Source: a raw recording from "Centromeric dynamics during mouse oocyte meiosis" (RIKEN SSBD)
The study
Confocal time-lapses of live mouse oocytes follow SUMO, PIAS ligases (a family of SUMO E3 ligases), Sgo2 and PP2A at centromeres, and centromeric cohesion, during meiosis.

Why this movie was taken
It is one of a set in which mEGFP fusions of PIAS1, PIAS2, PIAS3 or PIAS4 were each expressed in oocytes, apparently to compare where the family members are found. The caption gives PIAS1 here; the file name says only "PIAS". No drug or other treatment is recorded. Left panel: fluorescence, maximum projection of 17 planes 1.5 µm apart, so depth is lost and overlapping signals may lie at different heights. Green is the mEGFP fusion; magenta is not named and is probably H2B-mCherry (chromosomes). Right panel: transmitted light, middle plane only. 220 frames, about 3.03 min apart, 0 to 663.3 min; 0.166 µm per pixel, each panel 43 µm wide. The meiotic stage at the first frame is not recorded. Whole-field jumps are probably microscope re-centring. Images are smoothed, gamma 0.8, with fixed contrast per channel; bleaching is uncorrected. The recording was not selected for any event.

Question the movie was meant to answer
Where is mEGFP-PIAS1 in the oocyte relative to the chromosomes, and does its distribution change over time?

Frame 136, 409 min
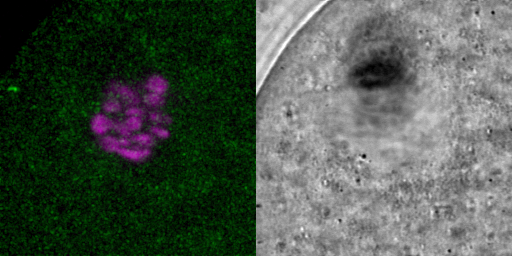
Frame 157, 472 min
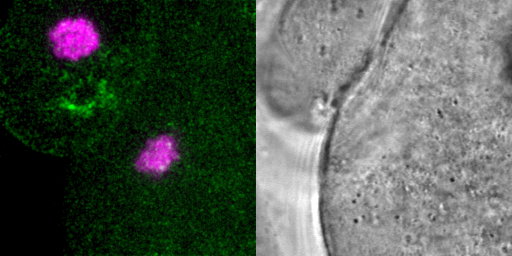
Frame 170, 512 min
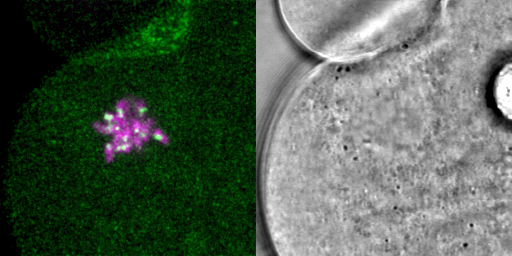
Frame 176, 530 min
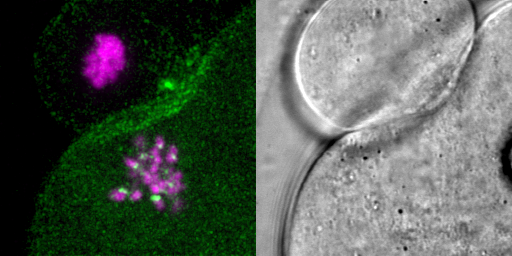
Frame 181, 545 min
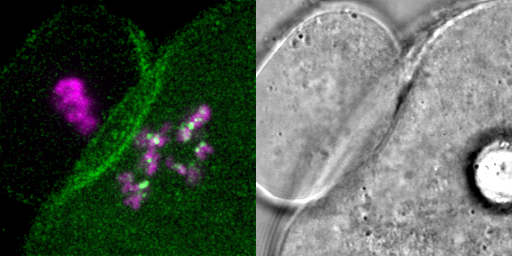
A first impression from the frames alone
PIAS1 gathers in persistent chromosomal foci around anaphase I, after about six hours of almost none. Seen: mEGFP-PIAS1 is undetectable or only in brief specks on meiosis I chromosomes. A few foci appear on the retained set at 424-433 min. They become distinct by 491 min and number ten or more at 506-512 min, many at chromosome ends. Condensation alone does not explain this, because bivalents were also condensed. Inference: new pericentromeric binding sites appear when arm cohesin is cleaved and sister centromeres resolve, or a CDK1-regulated block eases. The background says only that PIAS proteins were compared, so this step is not explained by it. Slowly rising fusion protein is the main rival, and a sister oocyte shows foci before anaphase, so the timing is not fixed to anaphase.

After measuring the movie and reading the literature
PIAS1 gathers on chromosomes around anaphase I
In all three mouse eggs that divided while making tagged PIAS1, a SUMO ligase, the protein was nearly absent from the chromosomes for hours and then gathered in spots around the first division; in two the spots appeared at about the time chromosomes separated and in one about 90 minutes earlier.

No movie here holds a PIAS1 oocyte in metaphase I, so the decisive test of whether anaphase is needed was not possible. What follows is timing and amount, not cause.

While the oocyte nucleus is intact, mEGFP-PIAS1 fills it; after nuclear breakdown it disperses and the bivalents are nearly bare. In this oocyte homologs part at about 424 min. Faint spots appear on the set that stays within minutes, the rise is sustained from 442 min, and 13-18 spots are counted by frames 169-193, many at chromosome ends. The signal then dips, peaks again near frame 163 and slowly declines. The observation stands. Cytoplasmic green rose 1.7-fold between the windows compared and focal excess about 19-fold, so proportional dilution of more protein is too small; a threshold response is not ruled out.

The rise repeats in both other PIAS1 oocytes that divided, 3 of 3. Timing varies: discrete foci start at +18, -90 and +3 min from anaphase. In L2 there are 43 foci an hour before anaphase, on bivalents still joined. Thus arm-cohesin cleavage was not needed to start recruitment in that oocyte; the other two are compatible with it. In L13 a faint chromatin-wide signal precedes anaphase by 75 min. Elapsed time predicts onset no better by foci (442, 449, 535 min), although chromatin-wide signal brings L13 to 457. A cell-state change such as falling CDK1 is a reasonable inference and is untested; persistence of foci for about four hours after anaphase argues against a simple version. PIAS2, one oocyte, gathers at bivalent ends before anaphase; PIAS4, one oocyte that never divided, shows no foci.

The polar-body set ends with less PIAS1 than the egg set in 3 of 3, but in the main movie the two are alike relative to their own cytoplasm for an hour, and in L13 the smaller cell is only presumed to be the polar body and keeps its signal past an hour. I do not claim a fate-dependent mechanism.

Maximum projection and display scaling limit the numbers, not the existence of the spots. The nearest paper opened, PMC8206635, reports SUMO2/3 at oocyte centromeres in meiosis I and II, without PIAS1 timing in the passages read. The likely source paper, recalled but unread, and the Fig1B file names suggest that PIAS enrichment after anaphase is its own result. I score the finding as real and probably already reported.

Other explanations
1. Rising fusion protein in strict proportion (about 10%): cytoplasm rises 1.6-2.1-fold in the three oocytes, much less than foci. A co-operative or threshold response to level (about 25%) is not excluded. 2. Elapsed time since nuclear breakdown (about 20%, overlaps with the above): sustained onset 442 (main), 437-449 (L2) and 457 min (L13), with anaphase at 424, 538, 532 min; but the L13 figure uses chromatin-wide mean signal, and by discrete foci L13 starts at 535 min, so agreement is only 2 of 3. 3. Cohesin cleavage or sister-centromere resolution (about 12%): timing fits main and L13 foci, contradicted by L2 as a necessary start; could still strengthen binding. 4. Depth, compaction or the dark droplet over the main metaphase I chromosomes (about 5%): the ratio uses adjacent cytoplasm and the rise repeats in two oocytes. 5. Over-expression or tag artefact: untested.

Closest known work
Nearest opened: PMC8206635 (passages), a review stating that SUMO2/3 co-localise to the centromeric region at MI and MII in mouse oocytes (citing Feitosa 2018). Same: SUMO machinery, cell, place. Different: no PIAS1 or time course in the passages read. Left as new relative to it: live timing of tagged PIAS1, but that is very probably in the source paper. Nearest overall: Ding et al. 2018, no PMC id found, not opened, recalled. PMC4268692 (opened, passages): worm mitosis; chromatin SUMO conjugates rise at metaphase under PIAS/GEI-17 and fall rapidly in anaphase, the opposite after anaphase. PMC1762334 (opened, passages): human PIASgamma is needed for sister separation and centromeric topoisomerase II; another family member, no PIAS live timing in passages read. PMC9656630 (opened): no match for SUMO or PIAS. PMC8629431, PMC8013787 (opened, passages): centromeric cohesin in oocytes; no PIAS result in the passages. PMC5222697 (abstract only): GEI-17/PIAS in worm oocytes.

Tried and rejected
Bleed-through (null in L2 metaphase I). Proportional cytoplasmic rise (too small). A single anaphase-locked onset (2 of 3 by foci, L2 about 90 min earlier). A single elapsed-time onset (2 of 3 by foci). Cohesin cleavage as necessary start (L2 only). PIAS4 L9 as the metaphase I hold test: flat ratio near 3.3, but a different protein and the measure is positive without visible foci, so uninformative. PIAS2: baseline already positive (1.05), onset depends on measure (451 or 500 min), and post-division values are negative because membranous green fills the ring; discarded. The proposed refutation test, a PIAS1 oocyte held in metaphase I, could not be run with these movies.

